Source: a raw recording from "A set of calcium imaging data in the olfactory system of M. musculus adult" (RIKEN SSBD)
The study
In vivo two-photon GCaMP imaging of the adult mouse olfactory system, from sensory neurons to mitral/tufted (M/T) cells, comparing activity during nasal airflow and during odors at several dilutions.

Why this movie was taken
It is one trial of a series pairing benzaldehyde or valeraldehyde (1:100) with periodic or continuous airflow; at least one other trial has the same caption. Here the labels indicate valeraldehyde 1:100 and periodic airflow, one artificial sniff per 0.6 s. The tissue is olfactory bulb, inferred to be M/T cell dendrites in glomeruli; GCaMP variant and mouse line are not recorded. Both panels show the same 509 x 24 µm strip (0.66 µm per pixel). Top: gray fluorescence, fixed contrast, lightly smoothed. Bottom: dF/F against the mean of 47-52 s, 4 µm blur: black no change, red +30%, yellow +80%, white +150% or more, blue -25%, cyan -50%. 207 frames, 0.106 s apart, each the mean of 3 scans, cover 47.0-68.8 s of a 76 s recording. Stimulus times are not recorded; odor onset near 54 s is inferred from sampled trials of the series, and offset is unknown. No motion or bleaching correction; detector offset not subtracted; the strip is a single narrow view.

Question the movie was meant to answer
Does fluorescence along the strip change during periodic airflow and around the odor, and if so where, when and in which direction?

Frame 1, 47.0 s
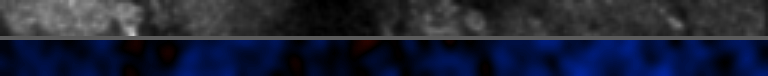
The strip crosses the input layer of the olfactory bulb, where mitral and tufted cells probably spread their apical dendrites inside glomeruli. In the mouse, each glomerulus collects axons from sensory neurons expressing one odorant receptor. Their glutamate excites the dendrites, while periglomerular and short-axon cells inhibit both the terminals and the dendrites. Calcium entering active dendrites brightens GCaMP, a slow readout of spiking and synaptic drive. Sensory neurons also respond to airflow itself, partly through mechanosensitivity, so each artificial sniff every 0.6 s could pace the bulb before any odor arrives. Valeraldehyde then tests whether odor adds to, replaces or suppresses that rhythm, glomerulus by glomerulus.

At this moment the tissue is in its pre-odor state. Bright, mottled neuropil at one end is probably a glomerular dendritic tuft; a dim gap separates it from fainter neuropil containing a ring about 11 µm wide, probably a cell body whose nucleus excludes GCaMP. Calcium sits slightly below the 47–52 s mean along much of the strip, most clearly in the half beyond the gap, with no strong activation anywhere. That fits a trough between airflow-driven rises, but one frame cannot separate this from slow drift or a small focus shift.

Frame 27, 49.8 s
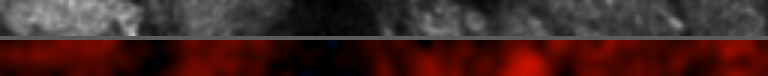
The airflow itself is probably driving the glomerular neuropil, which rises and falls together before the inferred odor onset. Calcium crests near 47.4, 48.0, 48.6, 49.2 and 49.8 s and bottoms out about 0.3 s after each, swinging roughly 10% above and below its mean on both sides of the dim gap. One cycle per 0.6 s is what each artificial sniff would impose through the sensory neurons, with M/T dendrites shedding that increment before the next. This supports the earlier reading of 47.0 s as near a trough. Companion trials with continuous airflow lack the rhythm, so it follows the pulsed air rather than heartbeat or breathing, although tissue movement caused by the pulses could add to it.

The strongest crest, about 15–18%, shifts from the neuropil beside the ringed cell, to that beyond the bright tuft, to a domain just past the ringed cell, so local gain varies modestly from sniff to sniff. The dim gap, with little labeled dendrite, changes least. The ringed cell swings less than the neuropil beside it, as expected for a cell body with weaker or filtered drive.

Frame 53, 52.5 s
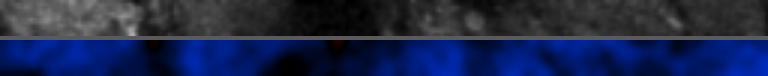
The neuropil is still being carried up and down by each sniff, with no lasting odor response. Calcium crests near 50.4, 51.0, 51.6 and 52.2 s and troughs near 50.1, 50.7, 51.2, 51.9 and 52.5 s, with the same swing of about 10% either way as before. The steady size suggests that sensory drive and calcium clearance are balanced from sniff to sniff. The dim gap barely changes and bright structures keep their places, so sideways motion is negligible, though small focus shifts linked to the air pulses remain possible.

The broad neuropil past the ringed cell runs ahead of the bright tuft by about 0.05 s, whereas the domain containing the ringed cell keeps time with the tuft and the glomerulus beside the tuft falls between. At 50.2 s the broad neuropil is already back to baseline while the tuft is still below, and at 51.1 s it is below while the tuft is slightly above. Glomeruli therefore differ in sniff latency, perhaps through receptor-neuron drive, inhibition or mitral versus tufted composition. One shared focus shift would not give each glomerulus its own timing.

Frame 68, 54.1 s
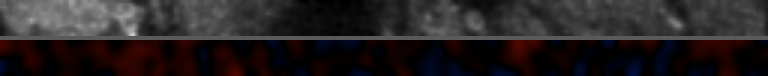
The neuropil completes three more airflow cycles, with crests near 52.7, 53.3 and 54.0 s, and is on its way down again at 54.1 s with no sign of an odor response. Each crest reaches roughly 5–20% above baseline and each trough, at 52.5, 53.0 and 53.7 s, about 10–15% below, as before. Sensory-neuron input probably drives each rise, with glomerular inhibition helping end it. In other mouse work, sensory input to glomeruli locks tightly to the sniff (PMC7378796).

The domain just past the ringed cell crests at 20%, 15% and 13% in turn, whereas the far-end neuropil crests at 8%, 18% and 15%. Local strength thus varies from sniff to sniff and not in step between glomeruli, which argues against a uniform brightness artifact.

At 53.8 s the far neuropil is already slightly above baseline while the bright tuft is still below, which fits its earlier timing. The near-baseline signal at 54.1 s is simply the falling phase of an ordinary cycle.

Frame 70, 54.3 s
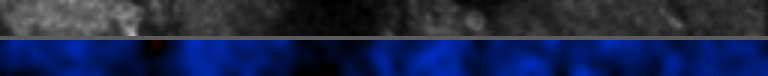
The M/T dendrites finish another airflow cycle, and calcium falls together into a trough 10–14% below baseline at 54.3 s on both sides of the dim gap. The preceding crest at 54.0 s was of ordinary height, and this trough is no deeper than those of the two sniffs before it. Waning sensory drive, calcium clearance and the local inhibition that helps end each burst are enough to explain the fall, and nothing calls for extra odor-driven inhibition here.

Most of the drop takes about 0.1 s, and earlier cycles fall just as fast, so this pace belongs to the usual rhythm and not to a special event. A small focus shift locked to the air pulses could still exaggerate every cycle. The bright tuft's inner edge and the gap change less, though undeducted detector offset would hide part of any fall where dendrites are sparse. At the inferred onset near 54 s, no odor-evoked excitation or suppression is visible yet.

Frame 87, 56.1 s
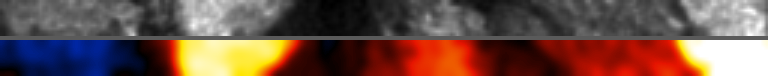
Valeraldehyde has probably now reached the sensory neurons, whose glutamate strongly excites M/T dendrites in selected glomeruli. Until 55.8 s the whole strip only cycles with airflow, by about 10% either way, low at 54.9 and 55.5 s and high at 54.6, 55.2 and 55.8 s. At 56.0 s the glomerulus between the bright tuft and the dim gap is already about 20% up and the far end about 10% up, while the neuropil between them is still falling toward its trough. By 56.1 s the first has risen to about 105% and the far end beyond 150%. The first domain is about 75 µm wide and sharp-edged, consistent with a single glomerulus. The domain holding the ringed cell rises by about 35%, through weaker or later input or out-of-focus signal.

This rise begins slightly before the airflow rise was due, as expected if odor input reaches the most sensitive glomeruli earlier in the sniff than the airflow response does. The bright tuft stays below baseline, but 56.1 s falls on its usual trough, so inhibition by neighbors is not yet shown. Such selective change in stable structures cannot be a focus shift. The effective onset here is about 56.0 s.

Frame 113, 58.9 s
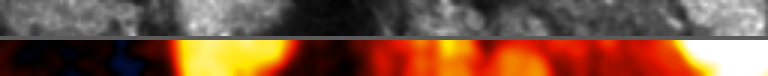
Odor drive now spreads to almost the whole strip beyond the gap within a single sniff, and the glomeruli then adapt at different rates. In the sniff that began at 56.0 s, the ringed-cell domain reaches about 80%, a domain about 40 µm wide just past it about 110%, and the broad neuropil beyond that about 120%, all by 56.3–56.4 s. The last two rise about 0.1 s after the first glomerulus and the far end, so they are probably later or less sensitive responders in the same inhalation.

The broad neuropil then adapts sharply, cresting at about 75%, 55% and 45% on the next sniffs. The 40 µm domain holds near 110–120% for two sniffs before easing to about 75%. The first glomerulus and the far end fall most slowly, cresting near 120% and 225% at 58.7 s, and keep much calcium between sniffs, whereas the others empty further. Receptor adaptation, presynaptic inhibition and postsynaptic inhibition could each produce such unequal decline.

The bright tuft still cycles, and its troughs are unchanged, but its crests shrink from about 10% to near baseline and come 0.1–0.2 s after those of the first glomerulus. Its airflow drive is thus cut or delayed during odor, hinting at suppression.

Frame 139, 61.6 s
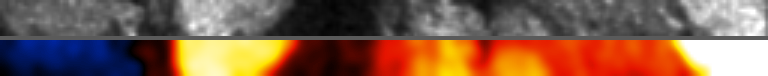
The odor response persists, with M/T dendrites reloaded by each sniff while slowly weakening. Crests in the first glomerulus ease from about 115% at 59.2 s to about 105–110% at 61.1–61.6 s, and its troughs fall from about 75% to 50–60%. The far end crests at about 220% and then 210%, with troughs near 85–110%. The drive is thus mostly sustained, but less calcium is carried over between sniffs, as receptor adaptation or presynaptic inhibition would produce.

The ringed-cell domain settles to crests of 60–70% and troughs of about 20%. The 40 µm domain past it crests near 70%, and the broad neuropil beyond near 40–48%, and both empty almost to baseline each time. "Sustained" and "reloading" glomeruli differ more in degree than in kind.

The bright tuft now rises only to about baseline at its crests, against about 10% before odor, while its troughs stay near −12%. Bleaching would have lowered crests and troughs alike, so it has lost airflow-driven excitation. Its crest also trails that of the first glomerulus by roughly 0.15 s. Interglomerular inhibition is a candidate, since short-axon cells extend processes to many glomeruli (PMC7304284), but reduced sensory drive would look the same.

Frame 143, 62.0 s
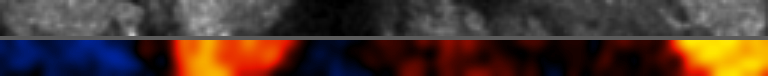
The M/T dendrites clear calcium together at the end of one sniff, unevenly across glomeruli. The ringed-cell domain and the 40 µm domain past it crest at about 65–73% at 61.7 s, then fall almost to baseline by 62.0 s. The broad neuropil drops from about 43% to 4%. The first glomerulus falls from about 107% to 46%, and the far end from just over 200% to about 70%. A trough is due now, so this could be the ordinary lull between bouts of sensory drive, although both strong glomeruli already sit slightly below their earlier odor troughs. Strong input probably leaves them calcium to spare.

The bright tuft keeps its own timing: it is still below baseline as its neighbors crest, reaches about baseline at 61.8 s, then falls to about −9%. Its crest trails the nearest domains by about 0.1 s and remains far smaller than before odor. Its troughs have stayed the same depth, which argues against bleaching and supports suppression or weaker airflow drive.

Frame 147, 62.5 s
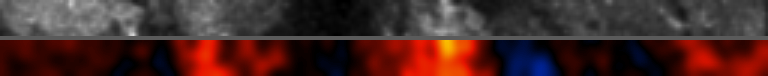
The odor drive is probably ending: the two most responsive glomeruli miss this sniff's reload, and their M/T dendrites simply keep clearing calcium. The first glomerulus slides from about 46% to 19% and the far end from about 70% to 16%, roughly halving every 0.2–0.3 s, as expected for GCaMP decay without fresh input. The 40 µm domain past the ringed cell also fails to reload and slips below baseline, and the broad neuropil rises only to about 14%, close to its airflow range. Ten odor-sized rises, one per sniff, have now passed since 56.0 s, so odor probably lasted about 6 s.

The airflow itself continues. The ringed-cell domain reloads from about 8% to 56% at 62.3 s, then begins falling. Before odor its crests were only about 11%, so residual odor, released inhibition or heightened airflow sensitivity must add to it.

The bright tuft swings from about −9% to +9%, its usual pre-odor crest, just as its strong neighbors quiet. That fits relief from suppression and rules out bleaching as the cause of its lost crests. These opposite, local changes are not a uniform focus shift.

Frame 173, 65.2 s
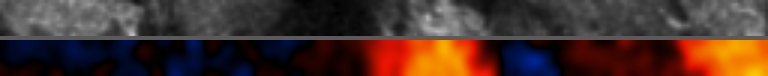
After the odor, glomeruli part ways: the first and the 40 µm domain are depressed, while the far end and the ringed-cell domain gain a large airflow response. The first glomerulus decays to baseline by about 63.0 s and then to about −15% at 65.1 s, with only a faint sniff rhythm. The 40 µm domain, strongly driven during odor, now cycles between about −20% and 0%. Loss of odor alone should restore their earlier rhythm, so receptor adaptation, presynaptic inhibition or dendritic after-inhibition probably mutes them.

The far end empties to near baseline at 62.7 s, then rebuilds sniff by sniff to about 65% at 63.0 s and 120% at 63.5, 64.2 and 64.8 s. The ringed-cell domain crests at 70–80%, six times its pre-odor size. A response that falls silent and then grows is hard to explain by lingering odor fading away. Raised sensitivity to airflow or post-odor rebound fits better; in a companion trial with continuous airflow, the far end stays near baseline after this odor.

The broad neuropil is back in its pre-odor range. The bright tuft crests at about 5%, between its odor and pre-odor values, so it is only partly released although the first glomerulus is quiet.

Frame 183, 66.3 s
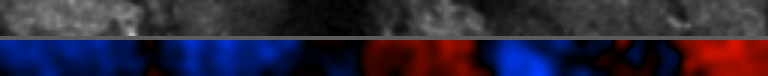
The far-end and ringed-cell domains are still reloaded strongly by each sniff, so their M/T dendrites have not returned to the weak pre-odor rhythm. Calcium crests near 65.3 and 66.0 s, one sniff apart, reaching about 110–115% at the far end and 72% in the ringed-cell domain. In the troughs at 65.7 and 66.3 s the ringed-cell domain drops to 11–15% and the far end to 20–30%. Such repeatable crests suggest raised airflow gain, or residual odor at sensitive receptors.

The first glomerulus reaches baseline at 65.3 s and edges to about 5% at 65.9 s, then falls to about −13%. Its airflow drive is therefore weakened, not abolished, and may be starting to return. The bright tuft crests with the far end, so its odor-period delay has gone.

The 40 µm domain just past the ringed cell still cycles, but between about −19% and −4%. Its airflow input survives on a lowered baseline, as adaptation of its own sensory neurons or lasting inhibition after strong excitation could produce. The broad neuropil beyond it keeps an almost normal airflow rhythm.

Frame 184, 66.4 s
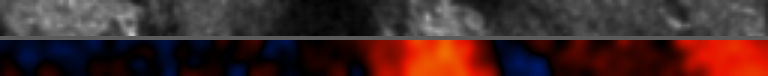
A new sniff is reloading the M/T dendrites, and the ringed-cell domain responds most steeply. Its calcium jumps from about 11% to 38% within one 0.1 s frame, while the far end climbs only from about 21% to 31%. The last crest was near 66.0 s, so this rise falls where the next sniff is due. The ringed-cell domain's lead probably reflects earlier or sharper receptor-neuron drive. The far end may simply crest later, as it has been the stronger responder until now.

The first glomerulus recovers from about −13% to baseline and the bright tuft from −10% to just below it, so both still receive airflow drive. The 40 µm domain just past the ringed cell rises by a similar amount, from about −19% to −5%. It therefore takes part in the sniff but starts from a lowered baseline, more like an after-effect of its own odor response than a block of its input. Fine detail sharpens along the strip, so a focus shift may add to the shared rise, but it cannot easily explain the ringed-cell domain's much larger gain.

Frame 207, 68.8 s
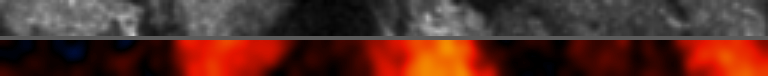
The first glomerulus, beside the bright tuft, regains its response to sniffs step by step, so its muting after the odor was temporary. Its M/T calcium crests at about 9% at 66.5 s, 21% at 67.1 s and 28% at 67.7 and 68.3 s, with shallower troughs each time, and is back to 28% at 68.8 s. Its pre-odor crests averaged about 11%, so the recovery overshoots. A shared focus shift cannot explain that selective gain. Receptor recovery or waning inhibition probably restores the response, and raised airflow gain, as already seen in the other two domains, may then carry it past its starting level.

The ringed-cell domain keeps cresting at 65–72%. The far end crests at about 90–95% through 67.8 s and 78% at 68.4 s, so its enhanced response is slowly declining from the earlier 120%.

The 40 µm domain past the ringed cell shows no clear recovery: its crests stay near 0% and its troughs near −17 to −20%, and the near-baseline value at 68.8 s is another crest. Its lowered baseline therefore outlasts the muting of the first glomerulus. The bright tuft crests at 5–8%, most of its pre-odor size.

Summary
Sensory neurons probably excite mitral/tufted dendrites glomerulus by glomerulus, while local inhibition, adaptation and calcium clearance shape each response. From 47 to about 56 s, artificial sniffs alone paced calcium cycles of about 10% either side of baseline. At 56.0 s valeraldehyde had probably arrived: a sharp-edged glomerulus about 75 µm wide rose past 100% and the far end past 150% by 56.1 s. Within the same sniff, about 0.1 s later, the ringed-cell domain, a 40 µm domain past it and the broad neuropil beyond rose by 80–120%. The broad neuropil adapted within a few sniffs; the others weakened slowly over ten. The bright tuft lost its airflow crests.

From about 62 s odor drive ended. The first glomerulus fell to about −15%, nearly silent, then recovered stepwise from 66.5 s. The 40 µm domain stayed on a lowered baseline. The ringed-cell domain and far end gained airflow responses six to ten times their pre-odor size.

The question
Yes, fluorescence changes with both stimuli. Airflow gives cycles every 0.6 s on both sides of the gap throughout, and these are absent before odor in continuous-airflow trials. Odor-period increases start at 56.0 s in the first glomerulus and far end, then everywhere else beyond the gap by 56.3 s, and stop after 61.7 s. The bright tuft goes the other way: its crests fall from about +10% to baseline while its troughs hold near −12%. After odor, the first glomerulus and the 40 µm domain are low while the ringed-cell and far-end domains stay high. A second valeraldehyde trial repeats the main sequence, with onset about 1.1 s earlier. Stimulus times are unrecorded and no odor-free trial was seen; pulse-linked focus shifts may add to the cycling.

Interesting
1. The far end falls silent at 62.7 s, then crests at 120% on airflow; the ringed-cell domain does likewise at 70–80%. Fading odor would not normally vanish and return, and with continuous airflow the far end stays quiet. Odor may leave airflow gain raised. The activity is clear, the cause open. A photoionization detector at the nose and imaging of sensory terminals would test it.

2. The first glomerulus goes quiet after its odor response and recovers about 4–5 s after odor ends. Receptor adaptation is plausible, as reduced peripheral input explains glomerular habituation to longer odors (PMC4585128), but presynaptic inhibition is not excluded. Imaging terminals and dendrites together, with GABA-B blockade, would separate them.

3. The bright tuft's crests shrink and lag by about 0.15 s during odor, then largely return. Bleaching is excluded by steady troughs. Interglomerular inhibition or reduced sensory drive could do this; silencing short-axon cells would test it.

